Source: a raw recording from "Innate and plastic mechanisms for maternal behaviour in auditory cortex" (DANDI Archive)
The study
Pups away from the nest emit ultrasonic distress calls, and virgin females can learn to retrieve them while co-housed with a mother and litter. The authors imaged excitatory or inhibitory neurons in the auditory cortex of female mice during tones, pup calls and calls morphed to be faster or slower.

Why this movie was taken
The collection compares sound responses between animals with different pup experience. This is a C57BL/6 pup-experienced virgin, left auditory cortex, in vivo two-photon imaging. The single grey panel shows a calcium indicator (type not recorded) in excitatory neurons; a cell brightens as calcium rises with firing. Prototypical pup calls, with the most common interval between syllables, were played; the session label lists 51f, p26 and js1, but sound times are not stored, so brightening cannot be tied to a call. Frames are about 0.26 s apart; the 59 s clip is raw frames 742-975 of 1220. A running mean of 3 frames (0.8 s) and slight spatial smoothing blur fast events. Contrast is fixed, gamma 0.7. Motion and bleaching are uncorrected, so tissue shifts or focus changes can mimic signals. Scale is not recorded; orientation may be rotated or mirrored. The excerpt was not chosen for its content.

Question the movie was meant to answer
Which excitatory neurons, if any, change calcium during a session of prototypical pup calls in an experienced female, and how?

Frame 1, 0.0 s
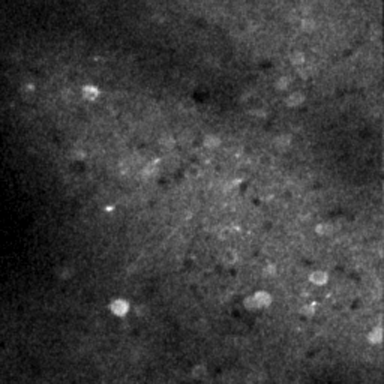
Excitatory neurons of the auditory cortex, probably in the upper layers, sit here in a mesh of axons and dendrites (neuropil) that also carries indicator. When such a neuron spikes, voltage-gated channels admit calcium, the indicator brightens, and pumps and buffers then clear the calcium over hundreds of milliseconds to seconds. Auditory cortical excitatory cells generally fire sparsely, so pup calls may recruit only a few. The experiment asks which ones do so in a female who has lived with pups.

At this moment most somata are dim, barely above the neuropil, consistent with low calcium and little recent firing, though weak expression or a cell lying out of focus would look the same. One neuron shows a bright cytoplasmic ring around a darker nucleus, the usual pattern for an indicator kept out of the nucleus. Others, including an isolated round cell and an adjoining pair, look filled throughout; they may hold high calcium, express heavily with indicator in the nucleus, or be cut off-centre. Small bright spots are probably processes or autofluorescent deposits, and the dark gaps are probably vessels or unlabelled cells. A single frame cannot separate activity from expression, so these brightnesses serve only as a baseline.

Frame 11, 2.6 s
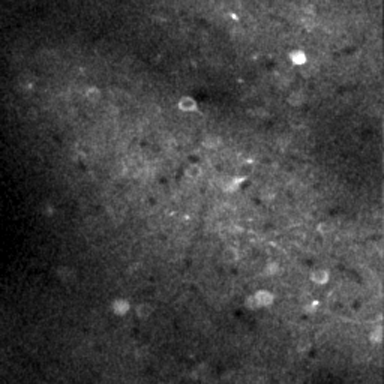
Individual excitatory neurons fire one after another here, as expected of sparse cortical coding, while the neuropil between them lights up together. A barely visible soma begins to brighten by 1.3 s and is intensely bright by 1.8 s. It has dimmed only slightly at 2.6 s, probably because a burst loaded it with calcium faster than pumps and buffers can clear it. By 2.6 s a second neuron, beside a probable vessel, has appeared as a bright cytoplasmic ring with a short process, and a wedge-shaped structure, perhaps a soma and dendrite, has brightened. The neuropil rises by about a sixth between 1.5 and 2.6 s, with several thin processes and puncta lit inside it, probably many axons and dendrites sharing an input. Adjacent landmarks largely hold still, so a focus shift is an unlikely cause, although slight blur near 2 s could contribute.

Meanwhile the isolated round cell and an upper-left soma dim over seconds, suggesting that their initial brightness was partly calcium left from earlier firing. The adjoining pair barely changes, which favours steady expression or sustained calcium. Calls may drive any of this, but spontaneous firing would look the same.

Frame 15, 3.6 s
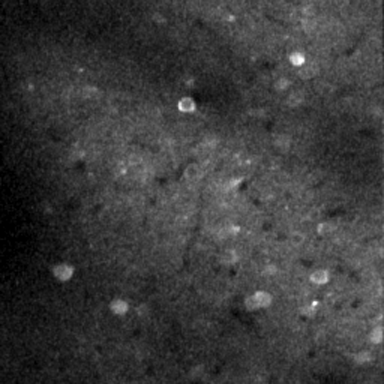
The shared neuropil signal decays here while individual neurons keep changing their calcium. The neuropil falls back over about a second, and the long thin fibres, several puncta and the process of the vessel-side neuron fade with it. A dark vessel-like line and the faint somata around it keep their places throughout, so the fibres more probably lost calcium together than slid out of the plane. This supports my earlier reading that they were active, though small movement cannot be excluded for single fibres. Synchronous neuropil activity often reflects shared input, which could be a sound or a spontaneous network event.

Against that background, the vessel-side neuron brightens until about 3.1–3.3 s and then dims slightly, a calcium transient just past its peak. The intensely bright neuron declines, consistent with calcium extrusion. A soma near the isolated round cell goes from a faint smudge to a ring by 3.1 s and a filled bright cell by 3.6 s. The nearby round cell and adjoining pair stay about as bright, which favours new firing, but its ring-to-filled change leaves a slight focus change open.

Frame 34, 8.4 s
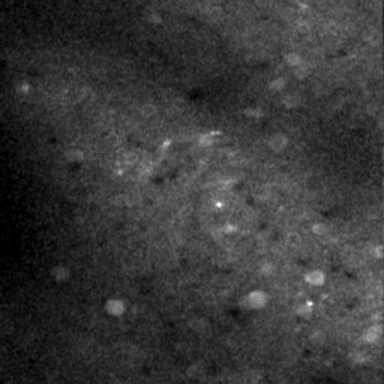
Three recently active neurons now return toward rest as pumps and buffers clear their calcium. The vessel-side neuron's ring fades most by 5.1 s and is nearly lost by 6.1 s. The intensely bright neuron and the soma near the isolated round cell sink to faint discs by about 6 s. Their faint neighbours and the dark vessel stay visible, and the round cell and adjoining pair hold steady, so focus loss alone is unlikely. This strengthens the case for a real transient in the soma near the round cell, which I had left open at 3.6 s.

Activity appears elsewhere: near the lower-right edge, a soma with a thin process and a branching cell brighten by 5.1 s, then mostly subside by 8.4 s. Cell and process lighting together suggests calcium entry along a firing neuron's dendrite. Fine central processes appear at 7.7 s and a punctum at 8.4 s, perhaps active neurites, but landmarks shift together by 8.4 s, so movement may contribute. Staggered timing fits sparse firing, whether call-driven or spontaneous.

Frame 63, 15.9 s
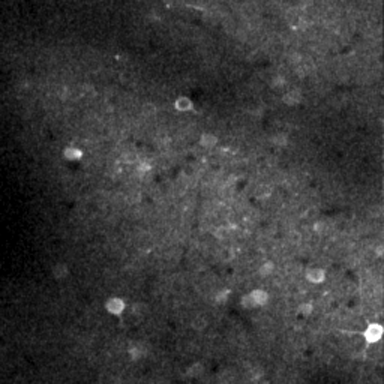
Excitatory neurons keep firing in turn, and by 15.9 s several hold high calcium together. A faint soma below the adjoining pair becomes a bright ring with processes by 9.7 s, then decays over about 3 s, consistent with a burst followed by extrusion. A central-left cell rises briefly near 9.5 s and again near 13.6 s. Beside the pair, a wedge-shaped cell starts to brighten at about 11 s, is near its peak by 12 s and fades slowly over the next few seconds. The tissue blurs strongly at 11.8–12.3 s, but the wedge's rise begins before that and outlasts it, so movement is not its main cause.

A faint left-hand soma is bright by 14.6 s, peaks near 15.1 s and is still raised at 15.9 s. Between about 15.3 and 15.9 s the lower-right edge neuron jumps to the brightest signal here, its processes lit too, probably from a strong burst with calcium entering its dendrites. A ring neuron, probably the vessel-side one again, rises in the same window, while the pair stays steady. Shared input, perhaps a call, or chance could explain this.

The isolated round cell now brightens as a ring with a process, so its earlier filled look may have reflected the imaging plane rather than nuclear indicator.

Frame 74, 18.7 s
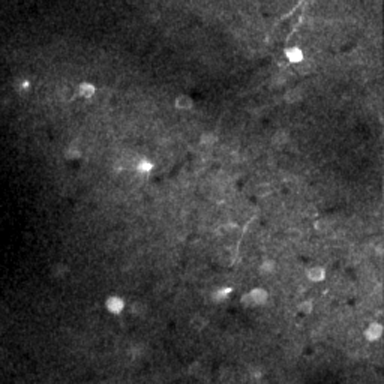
The active set of excitatory neurons turns over here: one group clears its calcium as another fires. The isolated round cell brightens sharply by 16.4 s, a long process lit below it, then fades slowly, as expected if a burst loaded calcium faster than pumps remove it. The left-hand and lower-right edge neurons dim, and the vessel-side neuron peaks near 16.8 s before dimming too.

From about 17.7 s the central-left cell flares again, more strongly than before. By 18.2 s the wedge-shaped cell beside the pair brightens once more, and the upper-right soma that burst at 1.3–1.8 s fires again, this time with branching dendrites lit; both are stronger at 18.7 s. Soma and dendrites lighting together suggests spikes back-propagating and opening dendritic calcium channels. The upper-left ring cell that dimmed at the start of the clip and a nearby punctum also rise. The adjoining pair stays steady, so movement alone is unlikely, though a plane shift could expose the central neurite, which has no visible soma. Clustered onsets within about 1 s could reflect shared input, call-driven or spontaneous, or coincidence among cells that fire repeatedly.

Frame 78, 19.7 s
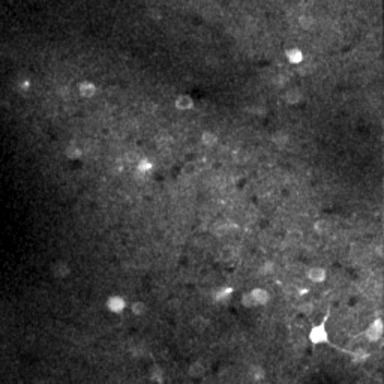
A pyramidal-looking neuron beside the lower-right edge cell fires strongly here; its soma lies where a soma with a thin process rose more weakly at about 5 s, so this is probably its second event. Its soma is barely visible at 18.9 s, a bright ring around a darker nucleus at 19.2 s, and uniformly bright, probably at display saturation, by 19.5 s. An ascending and a lateral process light with it, consistent with a burst of spikes invading the dendrites and opening calcium channels there. The lateral process runs toward the branching cell that was also bright near 5–7 s, and that cell brightens again now. Frame averaging stretches this onset, so the true calcium rise may be faster. Two puncta nearby brighten over the same period, perhaps active neurites.

The upper-right neuron's dendrites have lost more than half their signal by about 19.5 s while its soma stays bright. Thin dendrites, with more membrane per volume, can extrude calcium faster than a soma. The tissue slides slightly sideways, but landmarks keep their appearance through 19.7 s, so a depth change is unlikely to explain most of that loss. The central-left cell slowly dims, and the adjoining pair holds steady.

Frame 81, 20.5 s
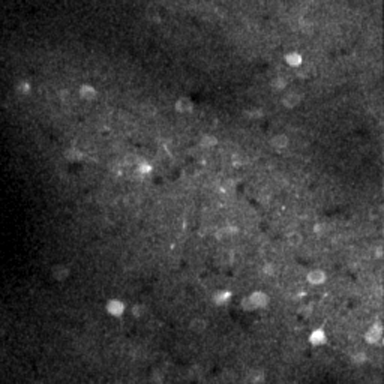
The pyramidal-looking neuron starts to clear its calcium after the burst, and no new soma clearly fires. Its soma shrinks from a saturated patch and is visibly dimmer by 20.5 s. The lateral process fades steadily until almost lost, while a thinner ascending process remains. Dendrites may extrude calcium faster than the soma, but display saturation hides the soma's early decline, so the two rates cannot be compared here. The edge cell's process is nearly gone by 20.0 s and its soma also dims.

Tissue movement contributes: cells drift together across the field, and at 20.5 s several short central neurites and puncta appear at once as the vessel-side gaps sharpen. These are probably fibres entering the plane, not simultaneous firing. The upper-left punctum now sits within a faint round outline, so it may be part of a soma. The adjoining pair and the ring cell near it stay bright, so losses elsewhere are not a uniform focus change.

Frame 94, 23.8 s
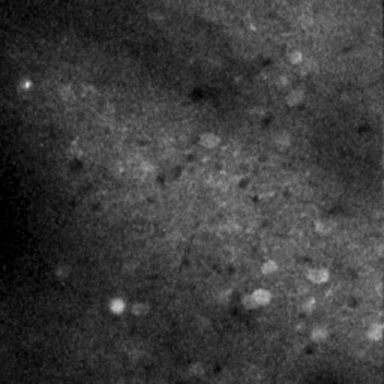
Excitatory neurons that fired in the last few seconds are now clearing their calcium, while the tissue probably moves to a slightly different depth. The pyramidal-looking neuron dims steadily through 22.0 s with its ascending process still visible, then is dull by 22.8 s and nearly lost in neuropil at 23.8 s. The upper-right, wedge-shaped and central-left cells also decline from before 22.0 s, when many landmarks were still unchanged, so pumps and buffers probably account for that early phase.

The later drop is less certain. Around 22.8 s the ring cell near the adjoining pair loses its dark nucleus and becomes a filled, lobed shape, the vessel-edge ring vanishes, and a soma above the pair sharpens by 23.3 s. These look like different slices through cells, though that soma could also be firing. The central neurites peak together at 21.0 s and are mostly gone by 22.0 s, fitting fibres crossing the plane, though a brief shared axonal signal remains possible.

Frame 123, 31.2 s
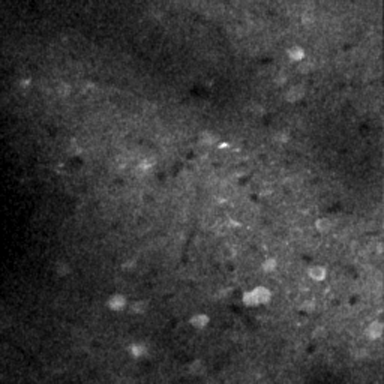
One member of the adjoining pair, the left cell, now fires strongly, so the pair no longer serves as a single steady reference. It is dim at 26.4 s. By 27.6 s its soma is at or near saturation, with an ascending branched process, a lateral one and finer ones below all lit, consistent with spikes invading the dendritic tree and admitting calcium there. The dendritic signal peaks near 27.9 s and is almost gone by 28.9 s, while the soma still keeps more than half of its rise and then halves in roughly another 1.5 s. Thin dendrites probably clear calcium faster. The right cell and nearby landmarks change little, which argues against a plane shift as the main cause.

Other neurons fire at different times. The wedge-shaped cell and a long fibre light by 25.1 s; the fibre is gone by 26.4 s. The ring neuron below the pair that fired at 9.7 s rises again, together with a lower branching cell, and both peak near 30.5 s; the upper-right soma strengthens modestly by 31.2 s. The lobed cell's return to a ring supports movement through the plane. Call-driven and spontaneous firing remain indistinguishable.

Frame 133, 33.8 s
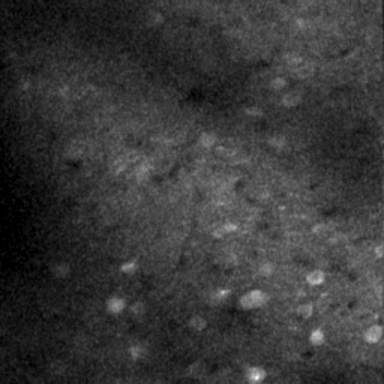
A pyramidal-looking neuron beside the lower-right edge cell, probably the one that burst at 19.2 s, fires again. Its soma goes from barely visible to a ring with a lit ascending process by 32.0 s, and is filled and probably saturated by 32.5–33.0 s, consistent with a burst invading its dendrite and opening calcium channels there. It is already dull by 33.8 s, having lost half its signal in about 1.3 s, close to the 1.5 s after its earlier burst, so its clearance looks similar each time. Neurons drift together and central detail blurs at 33.8 s, so movement probably adds to the last step.

Two somata between it and the ring cell brighten weakly by 32.0 s, then fade. Scattered puncta share that onset and are mostly gone by 32.5 s; they may be briefly active neurites or fibres crossing the plane. A lower-left soma rises by 33.0 s, as does a bottom-edge neuron with a short process, and the wedge-shaped cell beside the pair reappears at 33.8 s. Meanwhile the upper-right soma, the pair's left cell and the ring neuron below it dim, consistent with calcium extrusion.

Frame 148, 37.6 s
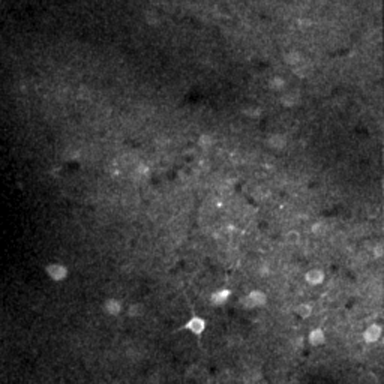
Two excitatory neurons fire strongly one after the other here, while the tissue first settles from a blurred state. The soma near the isolated round cell, the same one that fired at 3.6 s, stays faint until 36.4 s, is bright by 36.9 s with a fine process running from it, and remains raised. The ring-shaped neuron below the wedge-shaped cell, which also fired near 9.7 and 30 s, shows weakly at 35.8 s, dims by 36.9 s, then flares by 37.6 s with several thin processes lit. A sharp rise in cytoplasm and dendrites around a darker nucleus fits a burst back-propagating into the dendrites. Its weaker first appearance could be a small rise of its own.

The wedge-shaped cell brightens by 34.3 s and stays bright, implying repeated spiking or slow clearance. The pyramidal-looking neuron rises weakly again by 37.6 s. A central ring cell seen only at 35.1 s is ambiguous, because puncta sharpen with it after the 34.3 s blur. One central punctum, at the site that lit at 8.4 s, peaks near 35.6 s and declines gradually, more like calcium clearance in a neurite, though focus may contribute. The bottom-edge neuron fades.

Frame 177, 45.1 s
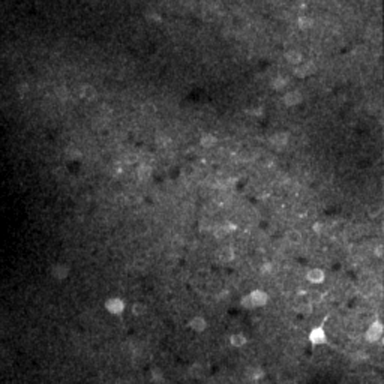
The excitatory neurons that were active at 37.6 s clear their calcium here while others fire in turn. The soma near the isolated round cell dims by 38.9 s and is faint by 40.2 s. The wedge-shaped cell follows more slowly. The lower-right edge neuron surges again from about 38.7 s, peaks near 39.2 s and then stays moderately raised for several seconds. The ring neuron below the wedge brightens again at 40.2 s, more strongly than at 37.6 s, so it probably spikes anew, then fades steadily.

The pyramidal-looking neuron beside the edge cell, faint at 40.2 s, rises modestly at 41.5 s, dips, climbs again from 43.3 s and is intensely bright with its ascending process lit by 45.1 s. It fires repeatedly, but without sound times that cannot be called tuning. The isolated round cell brightens by 40.2 s with a process, as at 16.4 s. The branching structure below it lights too, but it also lit near 30.5 s while the round cell did not, so it probably belongs to another cell.

An upper-left ring cell (38.9 s), a soma with processes near the upper margin (41.5 s) and a bottom-edge neuron (43.3 s) brighten only briefly. A different ring cell, low between the pair and the pyramidal neuron, appears by 45.1 s. The pair stays nearly steady, so movement alone is unlikely.

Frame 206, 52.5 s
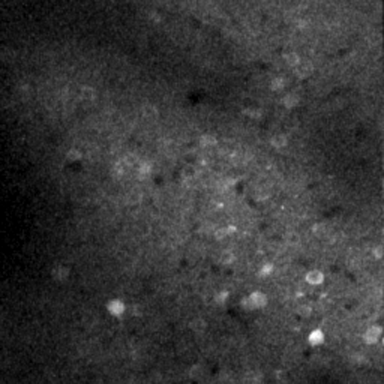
Excitatory neurons keep firing in turn here, and one fires again and again. The pyramidal-looking neuron beside the edge cell is near saturation at 45.3 s, falls by about a third by 46.9 s, recovers by 48.1 s, dips near 49.2 s and is bright again from 49.9 to 51.7 s. Peaks some 2–3 s apart mean that new bursts keep refilling it before pumps have cleared the last one. Its process vanishes at 46.3 s and returns by 47.6 s in step with the soma, so calcium clearing and re-entering is the likelier cause, though a slight focus change near 46.6 s may contribute. By 52.5 s the soma has dimmed and the process is nearly lost. The low ring cell has already faded by about 45.8 s, a brief transient.

The wedge-shaped cell brightens by 47.6 s and again near 49.9 s. The central-left cell, probably the one that flared at 17.7 s, peaks near 48.4 and 49.7 s, then subsides. The soma above the pair stays faint until 49.9 s, is intensely bright with a thin ascending process by 50.7 s, and has largely faded by 52.5 s, suggesting a brief burst. The pair and nearby ring cell hold fairly steady, favouring real transients. A compact spot below the ring cell, in the place of a punctum that lit at 19.7 s, glows weakly and flares at 49.9 s, perhaps an active neurite.

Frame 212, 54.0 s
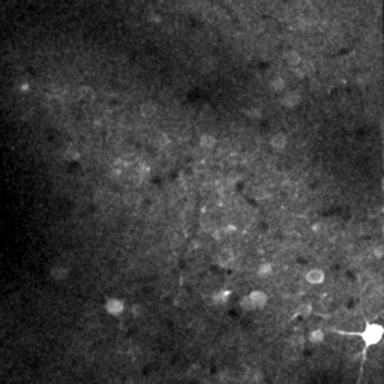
The lower-right edge neuron, probably the one that dominated at 15.9 s, fires very strongly again. Its soma is dull until 53.0 s, a bright ring around a darker nucleus at 53.3 s, and by 53.5 s its lateral process is lit. By 53.8–54.0 s the soma is uniformly saturated and a second, descending process is bright, consistent with a burst invading the dendrites and admitting calcium there. Saturation hides both the peak and whether calcium signal truly enters the nucleus.

The pyramidal-looking neuron beside it dims steadily as it extrudes calcium, so the two are out of step here. A far-left punctum brightens from 53.0 s and persists, perhaps a small slice of an active cell or neurite.

By 53.8–54.0 s a faint soma below the ring cell gains thin processes and fine central fibres emerge. The ring cell's nucleus also clears, so a small plane shift may contribute, but the nearly steady pair makes it an unlikely cause of the edge neuron's surge.

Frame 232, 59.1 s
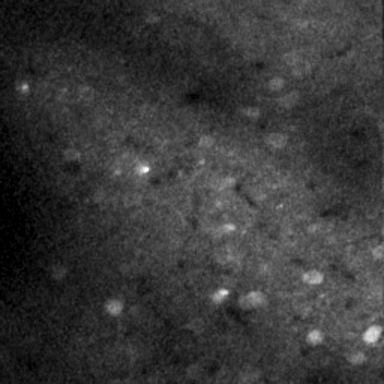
The pyramidal-looking neuron beside the edge cell fires again, about 2 s after its neighbour. Its soma is dull at 54.8 s but bright by 55.8 s with an ascending process lit, and it peaks near 57.1 s after a second step, consistent with bursts admitting calcium into soma and dendrite. A fainter process runs toward the branching cell, which lights beside it as it did near 19.7 s. This neuron has now risen at least ten times, strongly or weakly, at gaps from under 2 s to about 14 s, so no fixed rhythm is evident; irregular firing on shared or call-driven input would fit equally well.

The edge neuron clears calcium: its lateral process fades by 55.8 s, its soma more slowly. The pyramidal neuron dims steadily from 57.5 s to 59.1 s, its processes gone, mostly by clearance, though a small sideways slide at the end may add to it. The wedge-shaped cell returns at 58.9–59.1 s together with the central-left cell, while their neighbours keep dimming, so new firing is likelier than a plane shift. The central-left cell had also flared at 55.8 s, and a ring cell low between the pair and the pyramidal neuron is bright near 55 s. The far-left punctum fades by 55.8 s and rises again from about 57.1 s, so it flickers rather than staying lit.

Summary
Excitatory neurons of the auditory cortex fire sparsely; in awake rats, under 5% respond strongly to a sound at any instant [PMC2214813]. Spikes open calcium channels, the indicator brightens, and pumps and buffers restore the baseline over seconds. Throughout this minute a few cells were active at a time and the active set kept turning over, while many somata stayed dim. Near 2.6 s the neuropil also brightened together by about a sixth, then decayed. The lower-right edge neuron surged by 15.9 s, at 38.7–39.2 s and most strongly at 53.3–54.0 s. The pyramidal-looking neuron beside it rose weakly near 5 s, strongly near 19 and 32 s, repeatedly between 43 and 52 s, and again near 56 s. The left cell of the adjoining pair fired strongly by 27.6 s, the soma near the isolated round cell at 3.6 and 36.9 s, and a ring neuron near 9.7, 30, 37.6 and 40.5 s. Strong events often lit dendrites together with the soma, consistent with spikes invading them. Somatic signals mostly halved within about 1–2 s. The tissue also moved, most clearly at 11.8–12.3 s and 33.8–34.8 s and by slow drift around 22.8 s, so some appearances and losses, especially of fibres and puncta, may not be activity.

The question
The movie answers this partly. It shows that some excitatory neurons change calcium during the session, and how: mostly sparse, staggered, seconds-long transients, many of them repeated. The clearest are the edge neuron (15.9, 39.2 and 53.3–54.0 s), the pyramidal-looking neuron (18.9–19.5 s and later bursts), the pair's left cell (26.4–27.6 s) and the ring neuron (36.9–37.6 s). Each brightened far more than its neighbours, usually with processes lit. Across the followed cells, onsets were no more clustered in time than chance. The movie does not show whether pup calls drove any event, because sound times are missing. A recording of the same mouse during pure tones, in a different field, also contains brief transients of similar duration, so transients of this kind are not specific to pup calls. Nor can one animal show an effect of pup experience.

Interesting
1. The pyramidal-looking neuron rose at least ten times, at gaps from under 2 s to about 14 s. From 43 to 52 s its bursts came about 2–3 s apart, before its calcium had cleared. I am sure of the repeated rises, but they show no fixed rhythm; a stimulus, slow network state or chance could set their timing. Motion-corrected traces from all 1220 frames, aligned to sound times and compared with silence, would test it.

2. The edge neuron's three surges each preceded a rise in this neighbour by about 2–4 s, the second a weak one. That is too slow for a direct synaptic delay. The neighbour rose so often that one of its onsets followed within 4 s of more than half of all moments, so coincidence is a good explanation and my confidence in a link is low. Shuffled cross-correlation over the full session, then targeted stimulation of the edge cell, would test it.

3. The pair's left cell lost nearly all its dendritic signal within about 1 s of the peak while its soma kept more than half. The upper-right cell, the pyramidal neuron and the soma above the pair did likewise; the ring neuron much less so. Thin processes may clear calcium faster, having more membrane per volume, as is known for spines against dendrites [PMC2034355]. My confidence is fairly good for the pattern and moderate for the cause, because saturation hides the somatic peak and thin processes leave the plane easily. Faster volumetric imaging at lower gain, with a calcium-insensitive marker, would separate clearance from movement.

